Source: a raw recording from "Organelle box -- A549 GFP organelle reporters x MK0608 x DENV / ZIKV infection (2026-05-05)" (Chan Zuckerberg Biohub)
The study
Live A549 human lung adenocarcinoma cells carrying one GFP organelle marker and one mCherry virus reporter are filmed with or without dengue (DENV) or Zika virus, and with MK-0608, an inhibitor of viral genome replication, or its solvent DMSO.

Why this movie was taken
It is one of 16 fields of well B2, uninfected with DMSO, the vehicle control; fields may overlap and are not independent replicates. Top left: GFP-SEC61B, marking endoplasmic reticulum. Top right: label-free phase, one plane. Bottom left: mCherry pAL40, a DENV infection sensor; from general knowledge, not the record, such sensors are anchored in the endoplasmic reticulum and move into the nucleus when cut by the viral protease. Bottom right: merge, GFP green, mCherry magenta. Spinning-disk confocal, 0.353 µm per pixel. Four frames, at 0, 6, 12 and 18 h after the first; cells can move, divide or detach unseen between them. GFP is a maximum projection that may not span the whole cell depth; the mCherry projection is not stated. Fluorescence has fixed contrast, gamma 0.7, and can saturate; bleaching, drift and focus are uncorrected. No stain marks nuclei here.

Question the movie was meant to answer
Without virus or antiviral, how do the cells, their endoplasmic reticulum marker and the sensor's location and brightness appear over 18 h, and does anything change?

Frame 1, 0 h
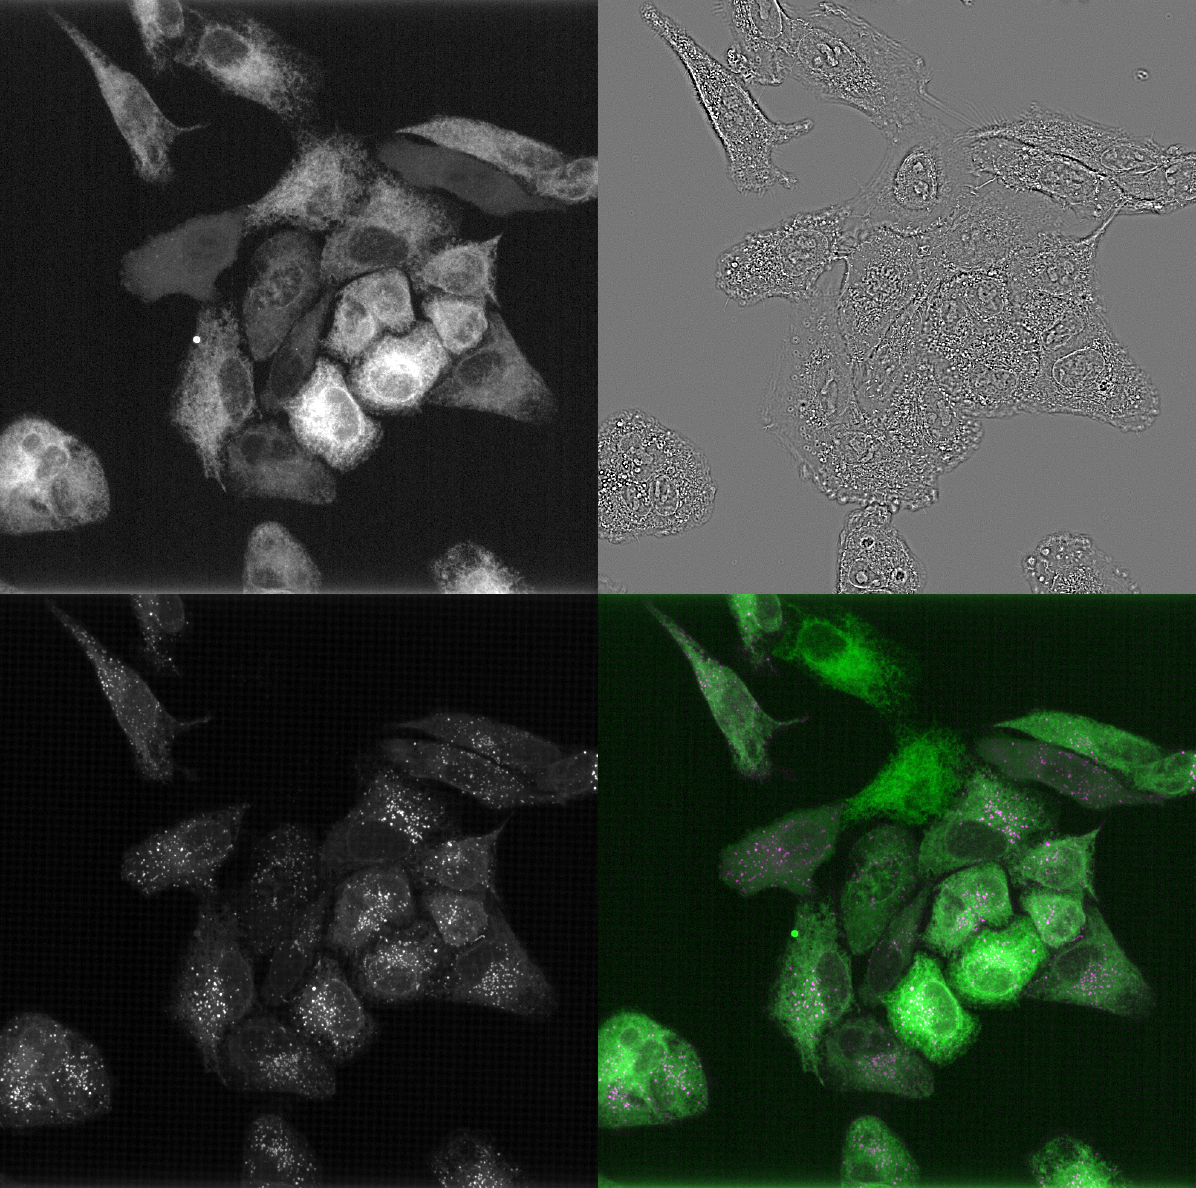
These are A549 lung epithelial cells, growing as a cohesive island with a few spread or elongated cells around it. SEC61B is a subunit of the ER translocon, the channel through which new secretory and membrane proteins enter the ER, so its GFP tag traces that membrane. Dengue virus replicates on ER membranes, where its protease would be expected to cut the sensor and free mCherry to enter the nucleus. With no virus here, the well tests whether the sensor stays intact and the ER keeps its normal form.

At the start, the ER of most cells looks ordinary: a lacy network reaches into the thin cell margins and continues into the nuclear envelope, seen as rims around many nuclei. Two low-GFP cells at the island's edge are exceptions. Their GFP is smooth, with no lace and at most a faint nuclear shadow, although other dim cells are still lacy, so much of their tag may not be on the ER. GFP level varies widely between neighbours, probably reflecting uneven transgene expression. The sensor forms a faint cytoplasmic haze plus bright puncta, often clustered beside the nucleus, and no nucleus clearly stands out above its cytoplasm, as expected without cleavage. The puncta may be lysosomes holding acid-resistant mCherry, or aggregates; no marker here decides. Two cells with strong GFP have almost no mCherry, so they could not report infection. In phase, most cells are flat and attached, with visible nucleoli, and none is clearly in mitosis.

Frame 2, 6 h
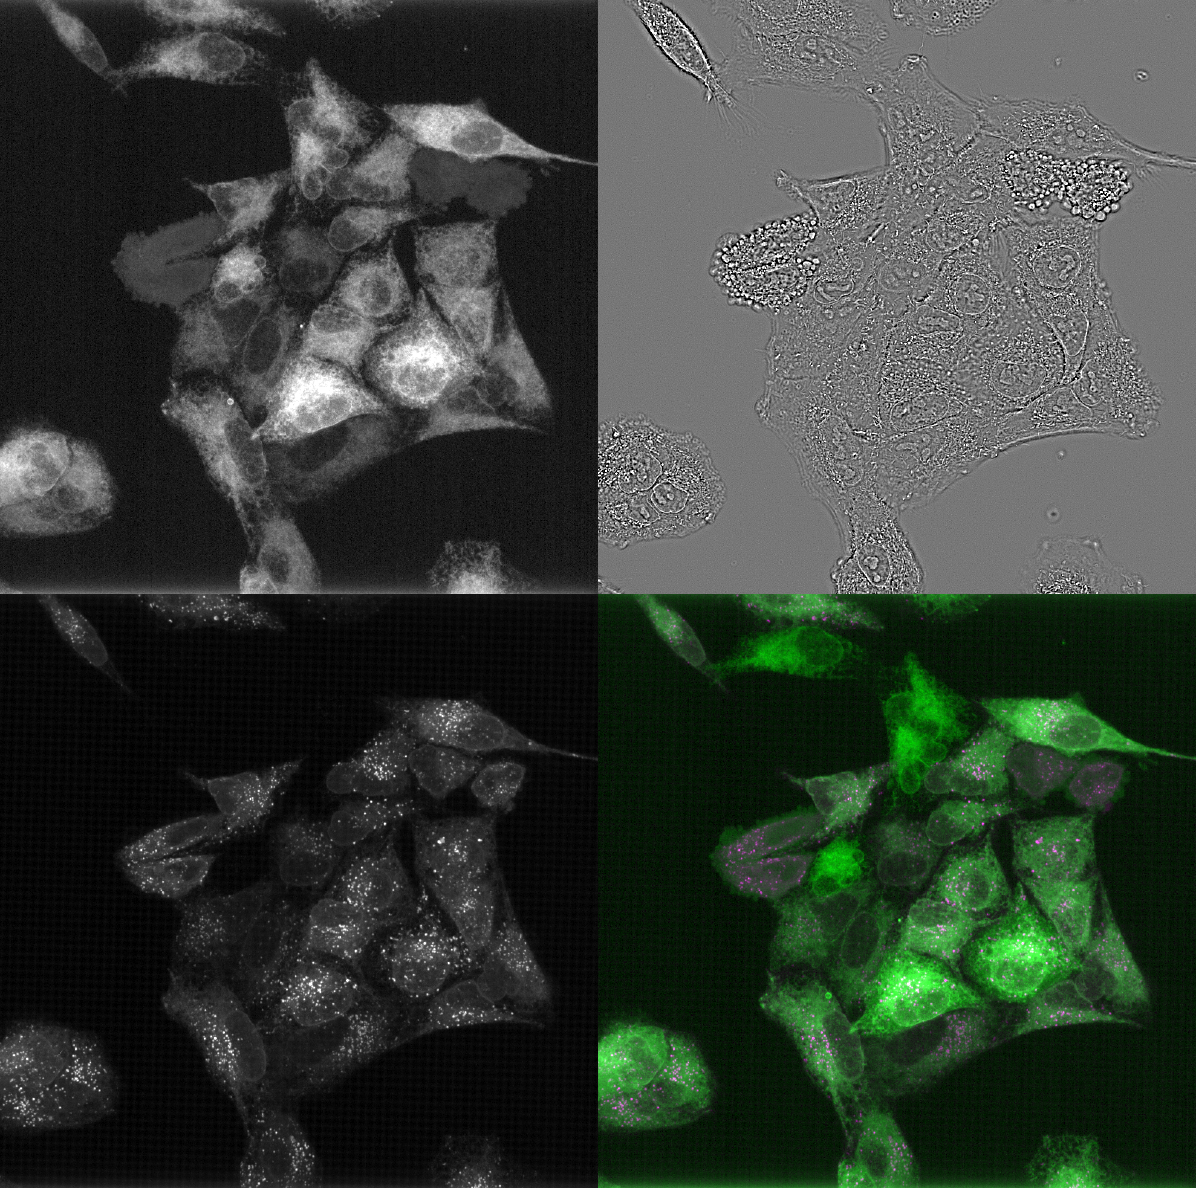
The island keeps growing and rearranging, and the sensor still looks uncut. At the island's edge, two smooth, low-GFP cells have each probably given way to a matched pair, suggesting divisions between frames. Both pairs are covered in round, bleb-like bodies in phase. Daughter cells often bleb as they respread, but dying cells bleb too, and vesicles or droplets could look similar, so their later attachment will help decide. Their GFP is even and reaches the knobbly cell edge while the sensor stays further in, so some GFP may be free of the ER.

At least three strong-GFP cells, and probably four, now lack the sensor, where there were two: one apparent cell holds two separate bright ER masses, each with its own rimmed compartments, so it is probably two overlapping cells. Two ordinary divisions would give four; so would one multipolar division beside an undivided cell, which could also explain the several compartments, and cells may have moved in. The largest compartment of one cell contains a nucleolus-like body in phase, favouring lobed or fragmented nuclei over vacuoles, though no DNA stain is present. A sensor-carrying neighbour is lobed too, so the trait is not confined to the sensor-free cells.

Elsewhere the ER remains lacy and continuous with nuclear rims. The sensor stays as cytoplasmic haze and puncta, with faint rims around darker nuclei, supporting ER anchoring without viral cleavage.

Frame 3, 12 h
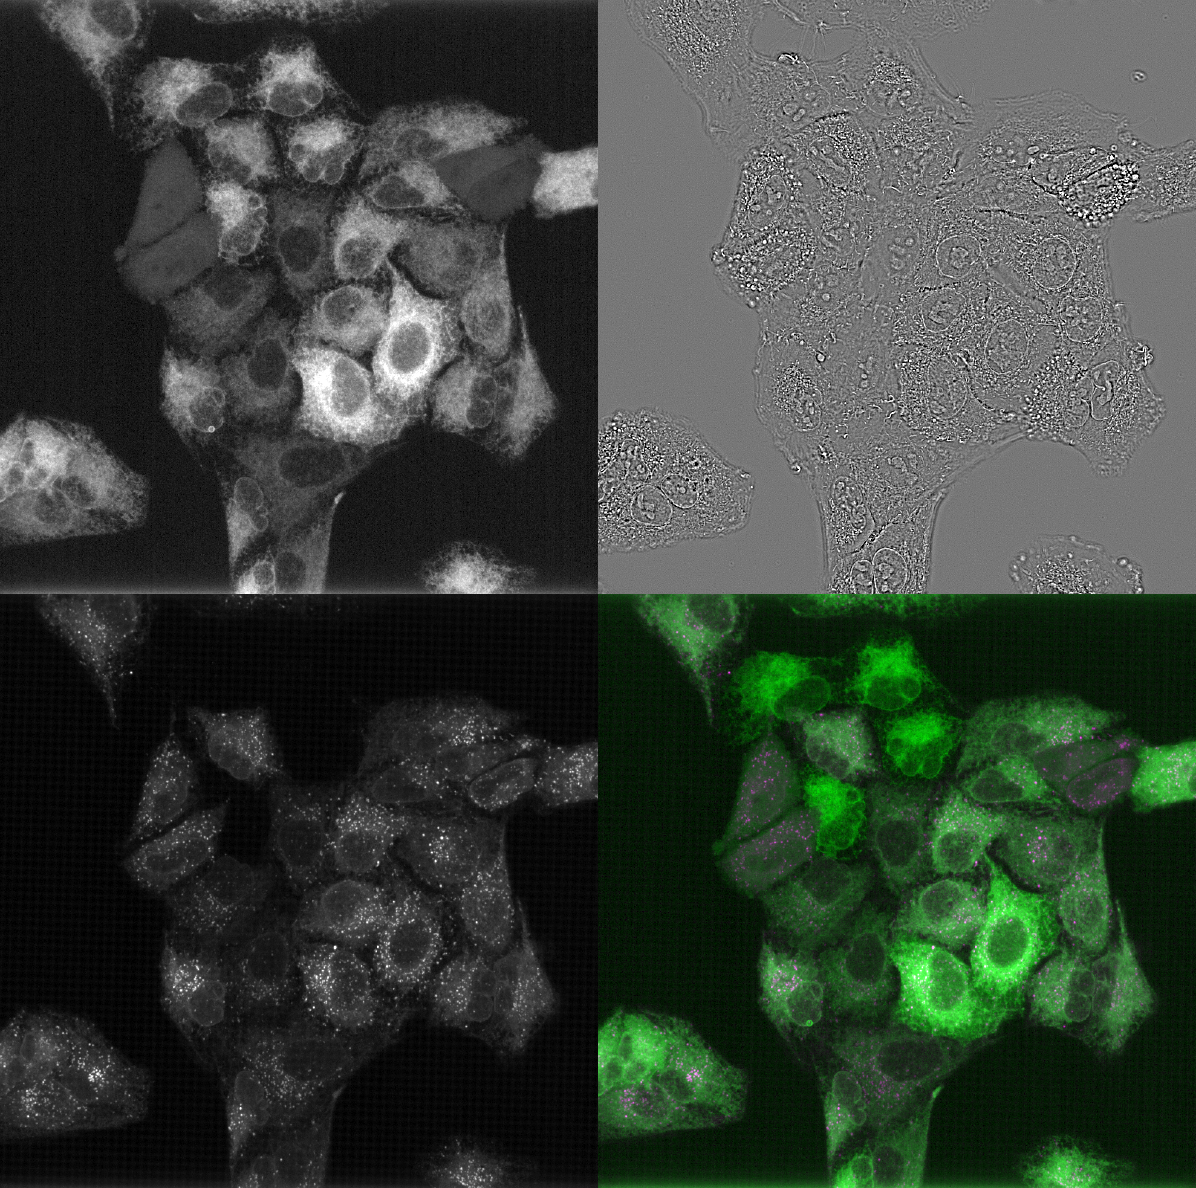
The island is still alive and spreading, and the sensor still looks uncut. SEC61B-positive cells cover about 56% of the field, up from 45% at 6 h, through some mix of spreading, growth and arrivals. One smooth-GFP pair has flattened into two broad cells with fewer round bodies, though one of them keeps many; in the other pair one cell has lost most of its bodies while its partner is still covered. All four remain attached, which favours living daughters over dying ones. Similar bodies now also lie over a neighbour with lacy ER, hinting that some are vesicles or droplets rather than division blebs. The pairs' GFP stays smooth, with no ER lace and at most a faint nuclear shadow, so it probably includes tag that is not in the ER, a lasting trait rather than a rounding effect.

Four strong-GFP, sensor-free cells are now distinct, the overlapping ones having separated. ER-rimmed lobes persist in them and in some sensor-carrying cells, and some contain nucleolus-like bodies in phase, again favouring nuclei over vacuoles.

The two brightest cells show clearer dark nuclei, probably from flattening. The brightest sensor puncta are about a quarter dimmer than at 6 h, while the haze between them is unchanged. Focus loss or bleaching alone should dim both, unless new sensor refills the haze, so turnover or dispersal of the punctate store is also possible. No nucleus clearly fills with mCherry.

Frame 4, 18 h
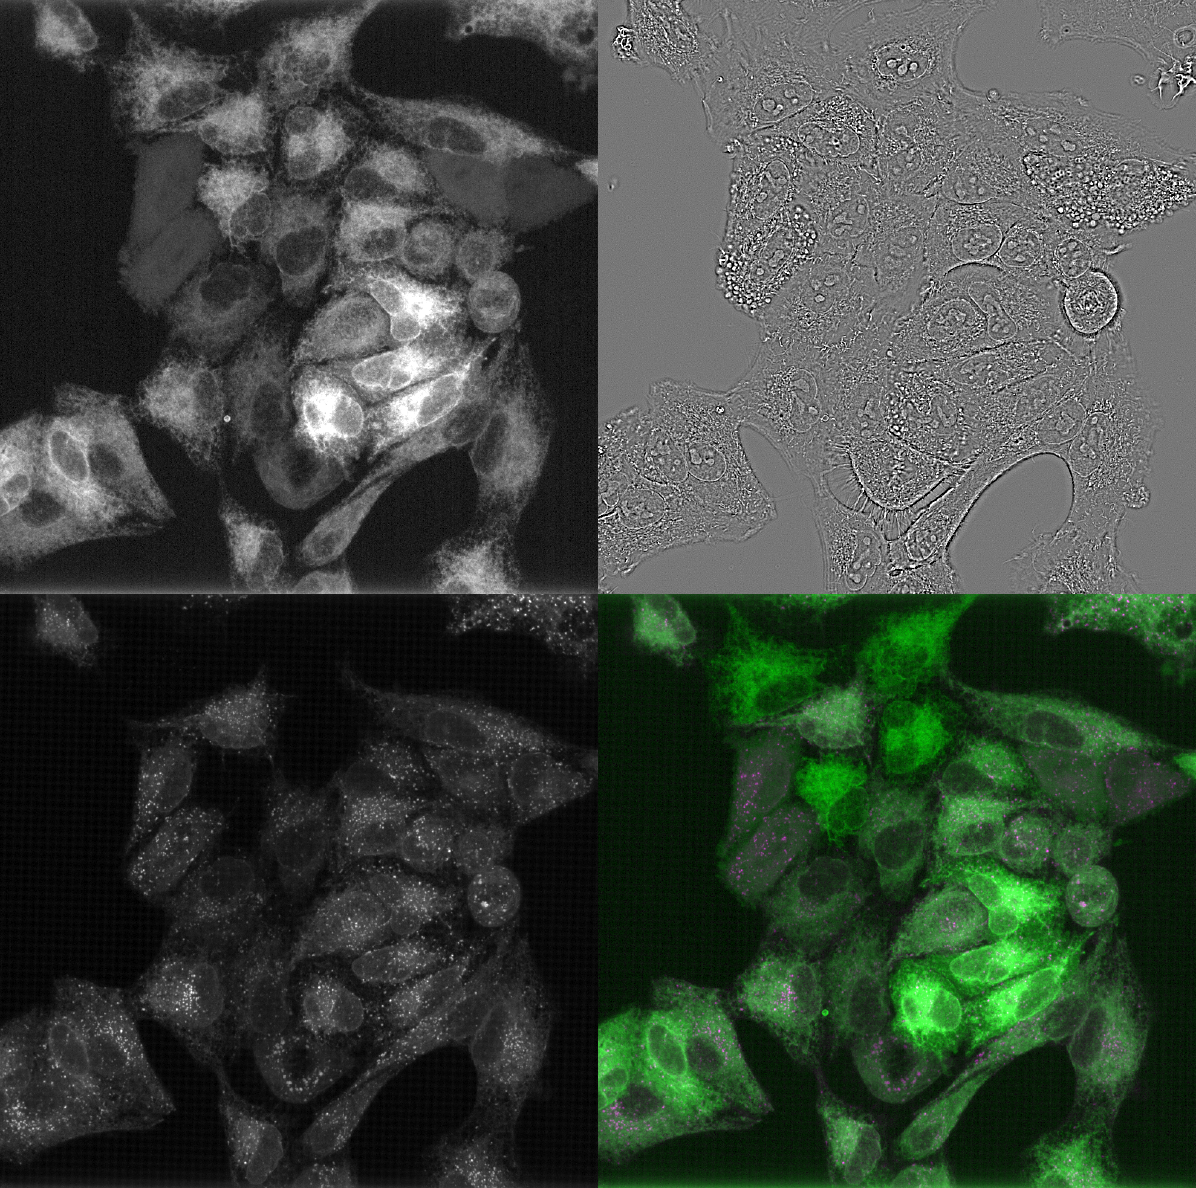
The cells are still dividing and rearranging, with no sign of sensor cleavage. One low-GFP cell at the island's lower edge is now in mitosis: its nuclear rim has gone, its ER and sensor puncta ring a clear zone about 10 µm across, and a narrow bar inside that zone in phase is probably the metaphase plate. In other human cells the spindle likewise lies in a zone free of SEC61B-marked ER (PMC9066052). The cell has drawn in its margin and left retraction fibres about 10 µm long, as cells do at mitotic entry (PMC9106588), so these fibres mark rounding for division rather than migration.

A second cell has rounded to about 17 µm, with a phase halo, no nuclear rim and a dimmer band through its ER. It is probably in mitosis too, though detachment is possible; sensor haze across its whole projection need not mean cleavage. Two small cells beside it stand where one broad cell lay, and are probably its daughters. The two brightest SEC61B cells have given way to four neighbours of similar brightness, all carrying sensor, so each probably divided and shared its ER between daughters.

A gap has opened along the lower edge, while a neighbouring group has spread up to meet the island. Both smooth-GFP pairs remain attached, but round bodies crowd three of their four cells, including one that was mostly clear at 12 h, so some may be recurring blebs, lasting vesicles or droplets. Sensor puncta have dimmed again without loss of haze. The four sensor-free cells remain sensor-free, lacy ER persists elsewhere, and no interphase nucleus clearly fills with mCherry.

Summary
SEC61B belongs to the channel that passes new proteins into the ER, so its GFP tag maps the membrane where dengue virus would replicate. The mCherry sensor probably sits on that same membrane until viral protease releases it, as in a published reporter of this type (PMC9640912). With no virus, the A549 cells kept growing, dividing and moving while the sensor stayed mainly outside nuclei.

At 0 h, most cells had lacy ER and nuclear rims, with sensor haze and puncta; two had smooth GFP instead. By 6 h, these two had probably each divided, and both pairs were covered in round bodies. Strong-GFP cells without sensor rose from two at 0 h to probably four by 6 h and clearly four by 12 h, several with lobed, ER-rimmed compartments. By 18 h, the two brightest SEC61B cells had probably become four. One cell was in mitosis, with a probable metaphase plate in an ER-free zone and retraction fibres around its drawn-in margin, and a second rounded cell was probably mitotic too. Both smooth-GFP pairs remained attached.

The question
The movie answers this partly. Cells stayed mostly attached, SEC61B-positive area grew from about 42% to 64% of the field, and division and island rearrangement were the main changes (6, 12 and 18 h). Lacy ER and nuclear rims persisted in most interphase cells in every frame, apart from the smooth-GFP lineages. Sensor remained cytoplasmic haze plus puncta, with no interphase nucleus clearly filling with mCherry, as expected without viral protease. The brightest puncta dimmed by about 40% over 18 h while the haze did not fall. Three other fields of this well and one uninfected MK-0608 field dimmed too, by 20 to 45%, so the cause is not peculiar to this field; bleaching with renewed synthesis, turnover and dispersal cannot be separated. Sensor-free cells are uninformative about cleavage. Six-hour gaps and unmarked nuclei hide brief events, and a DMSO effect is untested; that would need untreated wells.

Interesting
1. Smooth-GFP cells lack ER lace at every time, yet their sensor can outline a nuclear rim (0 and 12 h). They may express GFP detached from SEC61B. The round bodies many carry from 6 h need not share that cause, because similar bodies also lie over cells with lacy ER, here and in another field of the well; they may be blebs, vesicles or droplets. The smooth pattern is clear, the cause uncertain. Sorting these cells for a GFP immunoblot, plus membrane and lipid-droplet dyes, would test this.

2. Strong-GFP cells stay sensor-free as their number rises from two to four. Sensor loss or silencing may be inherited, though some cells may have moved in. I am moderately confident of inheritance. Frequent imaging for lineage, then PCR for the sensor gene in sorted cells, would decide.

3. Several cells, with and without sensor, hold ER-rimmed lobes, some with nucleolus-like bodies. These are probably lobed or fragmented nuclei from faulty mitosis, and could be mistaken for a viral or drug effect. In another field of this well one large cell was replaced by three close neighbours, as a multipolar division would do. I am moderately sure. A DNA dye with lamin staining, with and without DMSO, would test it.

